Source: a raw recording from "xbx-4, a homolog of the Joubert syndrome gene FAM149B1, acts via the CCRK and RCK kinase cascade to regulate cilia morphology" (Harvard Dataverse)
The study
The authors film GFP-tagged XBX-4 in sensory cilia of live C. elegans, wild type or mutant for dyf-18 (the worm's CCRK kinase), in AWA, amphid (head) and phasmid (tail) neurons, and use the movies for kymographs and particle velocities.

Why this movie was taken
It is one wild-type amphid recording of many. The deposit includes all recordings, both those used for kymographs and those filed as not moving or discarded, so movement should not be assumed. Grey is GFP::XBX-4, expressed from the xbx-4 promoter (promoter and tag order inferred from the file name). The field is the head, at the amphid cilia; dendrites and tissue autofluorescence may also show. Single plane, one channel, 512 x 512 px, 0.133 µm per pixel, 234 frames about 0.301 s apart, 0 to 70.1 s. No stimulus is recorded; age, immobilisation and orientation are unknown. Contrast is fixed with gamma 0.5, so bright spots may clip; bleaching is not corrected. The stack appears to have been motion-aligned: shifting black edges and whole-image jumps or rotations can be artefacts.

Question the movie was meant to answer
Where is GFP::XBX-4 in wild-type amphid cilia, and do any particles of it move along them, and if so in which direction and how fast?

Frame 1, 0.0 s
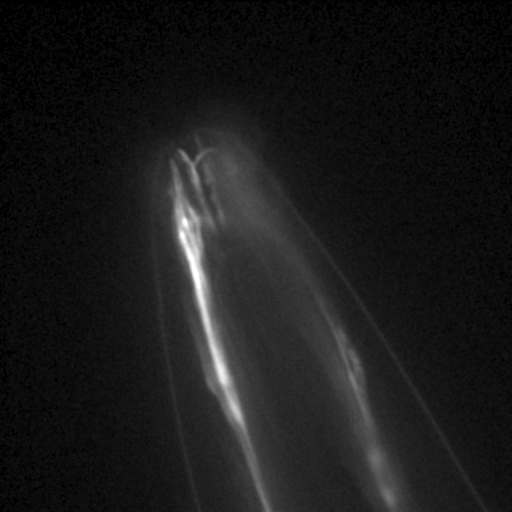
The worm's head holds two amphids, paired sense organs that sample the outside world. In each, sensory neurons send dendrites toward the nose; most end in rod-like cilia lying in a glia-lined channel open at the cuticle, while the wing neurons, including AWA, have more elaborate endings enclosed by the sheath glia. Cilia cannot make protein, so kinesin-II and OSM-3 carry intraflagellar transport (IFT) trains toward the tips and dynein returns them. In other studies, DYF-18 restrains this machinery and helps set cilium length. The movie asks whether XBX-4 rides such trains, moves otherwise, or stays put.

Here GFP::XBX-4 fills one amphid bundle strongly and almost continuously, then splits into fine strands near the nose, with two brighter patches where they separate. Those patches could be local accumulations or overlapping processes. The bright stretch exceeds the 7–8 µm typical of channel cilia, so it probably includes dendrite; the cilium–dendrite boundary is not resolved. Its posterior swelling, about 30 µm behind the strand tips, and the meshwork along the dimmer, defocused opposite bundle, at a similar depth, lie too far back for ciliary bases or wing endings and are probably dendrites that bend or spread apart. The curved filaments at the nose probably belong to other ciliated neurons. No train can be singled out, and one frame cannot show transport.

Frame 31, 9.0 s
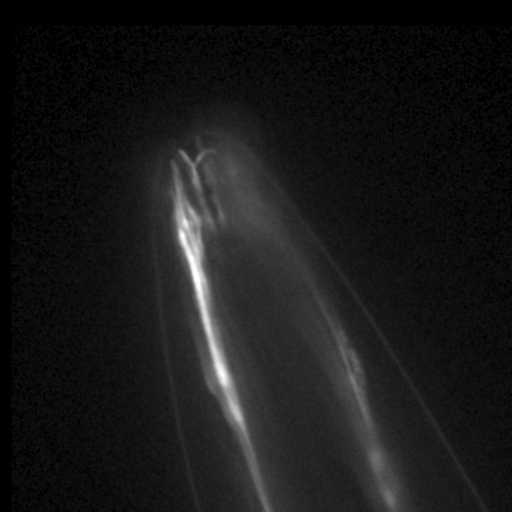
The amphid neurons keep the bulk of GFP::XBX-4 in almost the same arrangement for 9 s, but a small fraction starts to move. Two faint excesses leave the level of the front patch along the outermost strand at about 5 and 7 s and advance roughly 1–2 µm toward the tips. In other studies, IFT dynein subunits in these cilia move anterograde at about 0.75 µm/s in the middle segment and 1.2 µm/s in the distal segment (PMC3112216), so cargo on trains would be expected to crawl forward in this way. Two such short tracks are only weak evidence, and most XBX-4 shows no net redistribution.

The patch nearer the nose loses about a fifth of its signal in a single 0.3 s step at 3.3 s, while the posterior swelling 20 µm away gains about a fifth. Protein could not travel between them so fast, so the focal plane jumped; neither loss of XBX-4 nor bleaching explains the step. The persistence of both patches fits fixed accumulations or overlapping processes better than travelling trains. They lie roughly 9–10 µm behind the strand tips, so they could mark ciliary bases.

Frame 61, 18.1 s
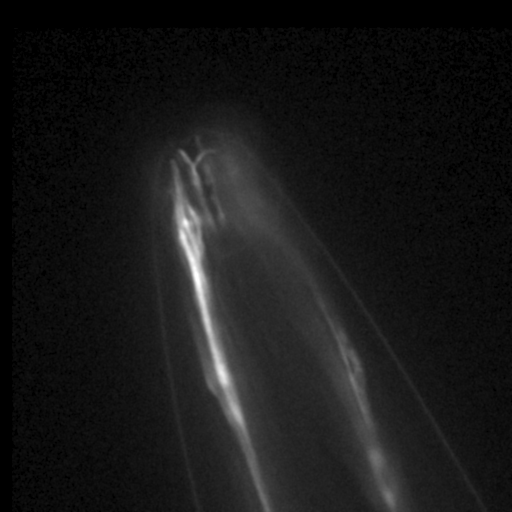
The amphid neurons carry XBX-4 toward the cilium tips along the outermost strand of the bundle, on top of a large pool that stays put. Over these 9 s at least three faint excesses, and one dark gap between them, start near the level of the front patch, about 9 µm behind the tips, and advance several micrometres toward the nose at about 0.5 µm/s. That is the speed reported for kinesin-II in these neurons (about 0.5 µm/s; PMC7018031), so XBX-4 is probably riding anterograde IFT trains. The excess is only a few per cent of the local signal and easily lost by eye. No returning particle can be followed.

The bundle, both patches and the posterior swelling keep their places. The patch nearer the nose regains a little brightness while the second patch and the swelling lose roughly 15%, so slow focus drift adds to bleaching; export from the cilia is not needed. Because strong signal probably continues well into the dendrites, much XBX-4 may be outside the cilia, perhaps as a soluble reserve or an excess from transgene expression. Exchange of individual molecules between dendrite and cilium would go unseen.

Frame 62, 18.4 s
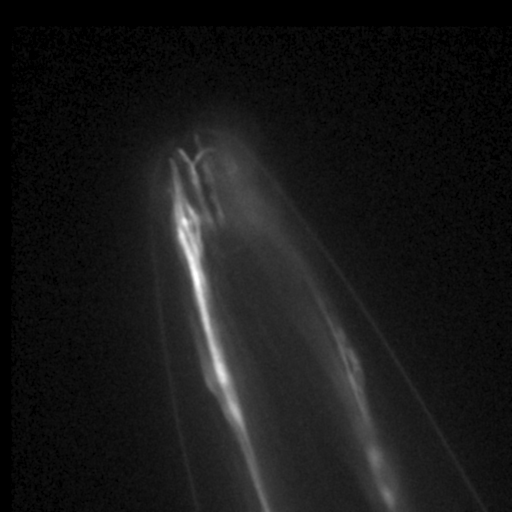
The amphid neurons show no XBX-4 redistribution in this 0.3 s step. In the bright bundle, both patches, the nose-end strands and the posterior swelling keep their order and spacing, and the opposite bundle keeps its meshwork. The slight displacement, just under 0.1 µm, is sideways and shared by separate structures across the head, so it reflects residual worm motion or imperfect alignment rather than transport.

The short interval is still informative about what could be detected. At the anterograde speeds known from other work, an IFT train would advance only about 0.2–0.4 µm between frames, and the slower excesses seen here on the outermost strand only about 0.15 µm. Such steps are larger than the shared shift but at or below the optical resolution. A train therefore shows itself only by moving relative to the fixed patches and keeping going over many frames, so one step this small cannot test whether XBX-4 is riding.

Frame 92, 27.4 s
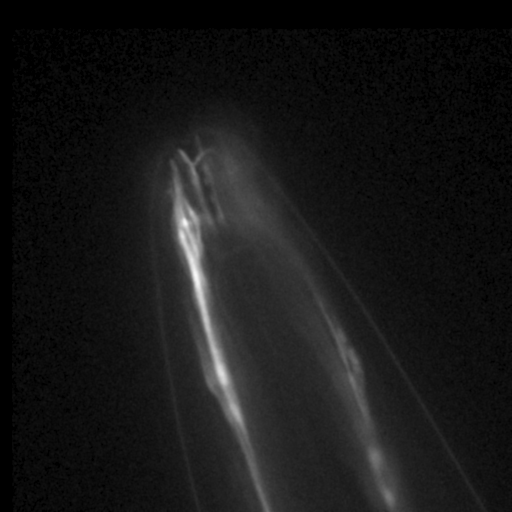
The amphid neurons go on sending XBX-4 toward the tips along the outermost strand. During these 9 s earlier excesses run out of view 5 µm or so behind the tip and new ones set off from near the front patch at about 20 and 26 s. They move slowly at first, about 0.4 µm/s 8–10 µm behind the tip, and at about 0.5 µm/s farther on. In phasmid cilia, single kinesin-II motors likewise start slowly, gain speed through the transition zone and then go faster (PMC11043347). This makes the level of the front patch a plausible ciliary base, though no base marker is present.

Most XBX-4 does not take part: both patches, the nose-end strands and the posterior swelling hold their positions. The second patch and the shaft behind it dim by roughly a tenth, while the patch nearer the nose does not, so bleaching and focus both contribute. No similar tracks appear along the neighbouring strands or the dendrites, where the cilia or their trains may be overlapped or out of focus. The opposite bundle's meshwork is also unchanged.

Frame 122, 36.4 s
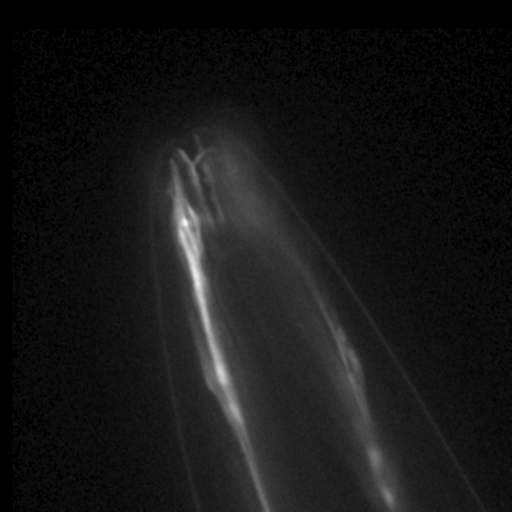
The amphid neurons keep loading XBX-4 onto the outermost strand, with further excesses leaving the level of the front patch at about 27 and 34–36 s and moving toward the tips. The clearest covers the stretch from 9 to 5.5 µm behind the tip at about 0.6 µm/s, between the 0.5 µm/s of kinesin-II (PMC7018031) and the 0.75 µm/s of trains driven with OSM-3 in the middle segment (PMC3112216). Both motors may therefore share the load. The bulk pattern still shows no net shift, as expected if only a few per cent of XBX-4 is moving at any time.

The straight part of the bundle dims by about a tenth more while the patch nearer the nose keeps its brightness and two spots in the opposite bundle brighten slightly. Focus drift on top of bleaching explains this better than protein moving between places.

The strand tips gain no bright cap, so delivered XBX-4 is not visibly piling up there; it must leave, disperse or arrive in small amounts. In human cells lacking FAM149B1, cilia are longer and IFT proteins accumulate at their tips, which suggests a regulatory role. XBX-4 could act from the moving fraction, the stationary pool, or both.

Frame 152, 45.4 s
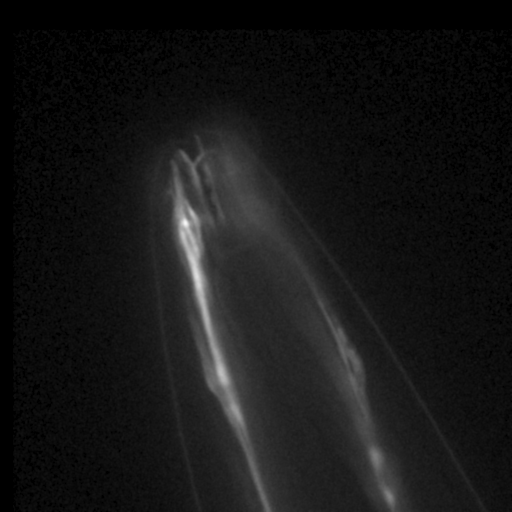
The amphid neurons send fewer visible excesses of XBX-4 along the outermost strand in this interval. One that set off earlier reaches about 5.5 µm behind the tip near 40 s. From about 43 s another emerges from just behind the level of the front patch and creeps forward at only about 0.3 µm/s. A slow start at this position is what docking and passage through the transition zone look like in other C. elegans cilia (PMC11043347), so this is probably a train entering the cilium.

The patch nearer the nose is still a compact spot after 45 s. A micrometre-sized excess of freely diffusing protein would normally disperse within seconds, so it probably reflects binding sites that hold or continually recapture XBX-4, or simply a thicker or overlapping part of the cells. A ciliary-base anchor would fit, and the trains starting beside it add some support, but without a base marker that remains a guess.

The bright bundle dims by another tenth, while two spots in the opposite bundle brighten by several per cent and its fine forward process looks a little sharper. That pairing suggests a slow tilt or focus change added to bleaching, rather than protein moving between places.

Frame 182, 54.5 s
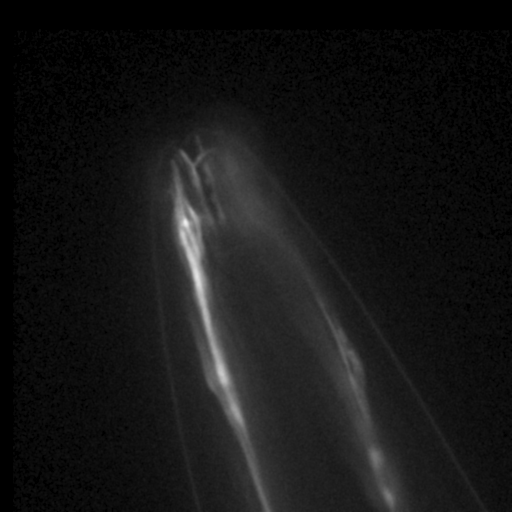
The amphid neurons now move the clearest packet of XBX-4 in the recording up the outermost strand. It passes 9 µm behind the tip at about 46.5 s, then runs forward steadily at about 0.5 µm/s to about 5.3 µm behind the tip at 54.5 s, adding about 5–10% to the local signal. The speed and unbroken direction fit an anterograde IFT train; diffusion would spread the packet instead of carrying it forward intact. Nothing comparable returns toward the dendrite. The two patches, the other strands and the posterior swelling stay in place, so this is a small moving fraction above a stationary or exchanging pool.

Just behind the patch nearer the nose, the bundle resolves into two or more closely parallel processes that merge farther back. Overlap between neighbouring neurons could therefore contribute to the patches' brightness, leaving anchoring at ciliary bases less certain than the spot's persistence suggested.

At about 49 s the bundle brightens by 7–12% in one frame while two spots in the opposite bundle dim by about 10%. So sudden and opposite a change is a small focal-plane jump, partly reversing the earlier drift, and not a transfer of protein.

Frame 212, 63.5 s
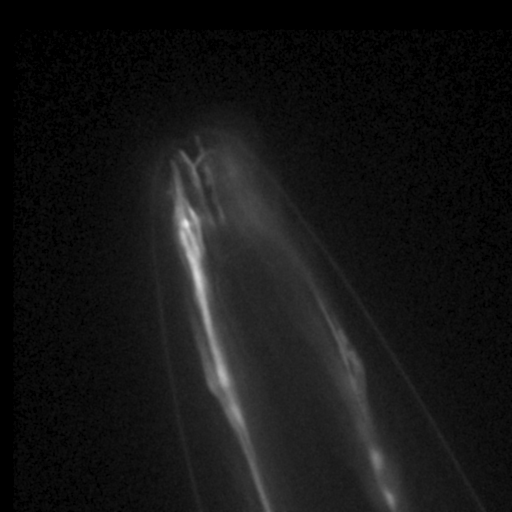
The amphid neurons continue anterograde transport of XBX-4, but more faintly. The bright packet fades into the thin strand about 4.7 µm behind the tip near 56 s, where the signal becomes too dim to follow it onward. A weaker one passes 9 µm behind the tip at about 57 s and reaches 5.5 µm by about 63 s, close to 0.6 µm/s. No returning packet is visible.

After about a minute, the patches still neither disperse nor migrate, so they report a stable local excess or fixed overlap rather than passing cargo. Beside the bright bundle, a dimmer process runs alongside and meets it at the swelling, which supports dendrites spreading and rejoining there. The opposite bundle also keeps two bright spots behind its meshwork, which stay in place. In other studies, vesicles in C. elegans dendrites can travel at around 1 µm/s, so these spots are probably thickenings, bends or crossings of dendrites rather than carriers in transit. They brighten by about a tenth while the bright bundle dims by about as much, so focus drift accompanies the bleaching.

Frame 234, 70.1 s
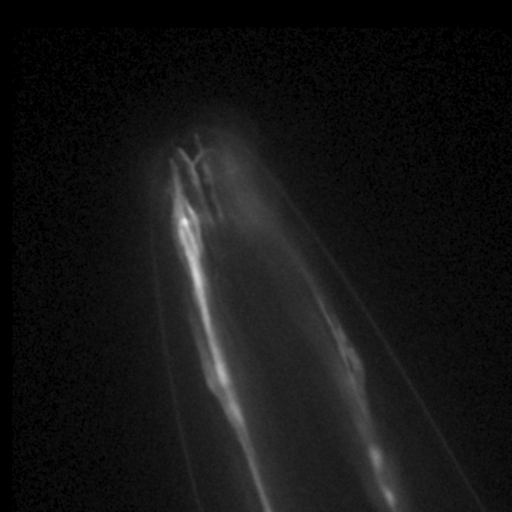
The amphid neurons end the recording with the bulk of GFP::XBX-4 where it began, while one more packet sets off. It leaves the level of the front patch at about 65–67 s and moves toward the tips at about 0.5 µm/s, covering roughly 2 µm before the recording stops. In all, about ten such excesses ascend the outermost strand in 70 s, slower near the patch (about 0.4 µm/s) than midway along (0.5–0.6 µm/s) and perhaps faster still nearer the tip. Such acceleration fits trains passing from kinesin-II toward OSM-3, although neither motor is labelled.

The compact spot sits at the front of the parallel processes and the brighter stretch behind it where they merge, with a darker gap between. The second "patch" of my earlier notes is thus better read as converging processes than as a discrete accumulation, while the front spot could still be an anchored pool.

This recording therefore gives XBX-4 a direction and a speed on one strand: anterograde, about 0.5 µm/s. No return is detected, but returning molecules that are sparse or dim would be missed. Most XBX-4 remains in a stationary or balanced pool.

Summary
C. elegans amphid neurons extend dendrites to the nose, where their cilia sample the environment. Because cilia cannot make protein, kinesin-II and OSM-3 drive IFT trains toward the tips and dynein returns them. XBX-4 could ride these trains, diffuse, or be held in place.

At 0.0 s GFP::XBX-4 fills one amphid bundle from the nose-end strands back into probable dendrite, with a posterior swelling about 30 µm behind the tips. The opposite bundle is dimmer and partly out of focus. This bulk arrangement persists to 70.1 s: tips gain no bright cap, and a spot about 9 µm behind the tips stays put. The brighter stretch behind it, first called a second patch, is better read as merging processes. Above this pool, about ten faint packets move toward the tips along the outermost strand, starting near the level of the spot; the clearest runs from about 46 to 56 s. Brightness changes mix bleaching with focus: the main shaft loses nearly half its signal, the spot about a fifth, and two spots in the opposite bundle gain about a tenth or more, with sudden focal jumps near 3.3 and 49 s. Small shared shifts fit worm motion or alignment.

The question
GFP::XBX-4 occupies the nose-end strands, which probably include amphid cilia, and continues into probable dendrites. Without a base marker, the ciliary share cannot be measured.

Particles do move. On the outermost strand, between about 9 and 5 µm behind the tip, XBX-4 packets travel anterograde at about 0.5 µm/s: about 0.4 µm/s near the start, 0.5–0.6 µm/s midway, and perhaps 0.75 µm/s nearer the tip. This fits IFT by kinesin-II (about 0.5 µm/s; PMC7018031) joined by OSM-3 (about 0.75 µm/s together; PMC3112216), though no IFT protein is labelled. Each packet adds only a few to about 10% to the local signal, so transport is hard to see in single frames. No retrograde movement is detected, but packets adding less than about 8% at 1.2 µm/s could be missed. Other strands and the dendrites show no tracks; overlap, focus or sparse cargo could hide them. Most XBX-4 is stationary or in balanced exchange.

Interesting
1. The packets start slowly beside the persistent front spot and then speed up, as IFT motors do on entering other C. elegans cilia (PMC11043347). The spot may be a ciliary-base pool where XBX-4 is loaded, or merely overlapping processes. Moderate confidence in the slow start, low in anchoring. Test with a transition-zone marker such as MKS-5, a labelled IFT protein to show co-movement, and photobleaching of the spot alone.

2. XBX-4 is strong far behind the probable cilia, so the neurons may hold a dendritic reserve, or the transgene may overload ciliary entry. High confidence in signal outside cilia, low in its cause. Compare with endogenously tagged XBX-4, and photoconvert the dendritic pool to see whether it enters cilia.

3. XBX-4 goes up visibly but is not seen coming back, and no cap forms at the tip. It may leave trains along the way and diffuse back, or return in packets too dim to detect. Low confidence either way. Faster imaging after bleaching the cilium, in wild type and dyf-18 mutants, would show whether return is directed or diffusive.

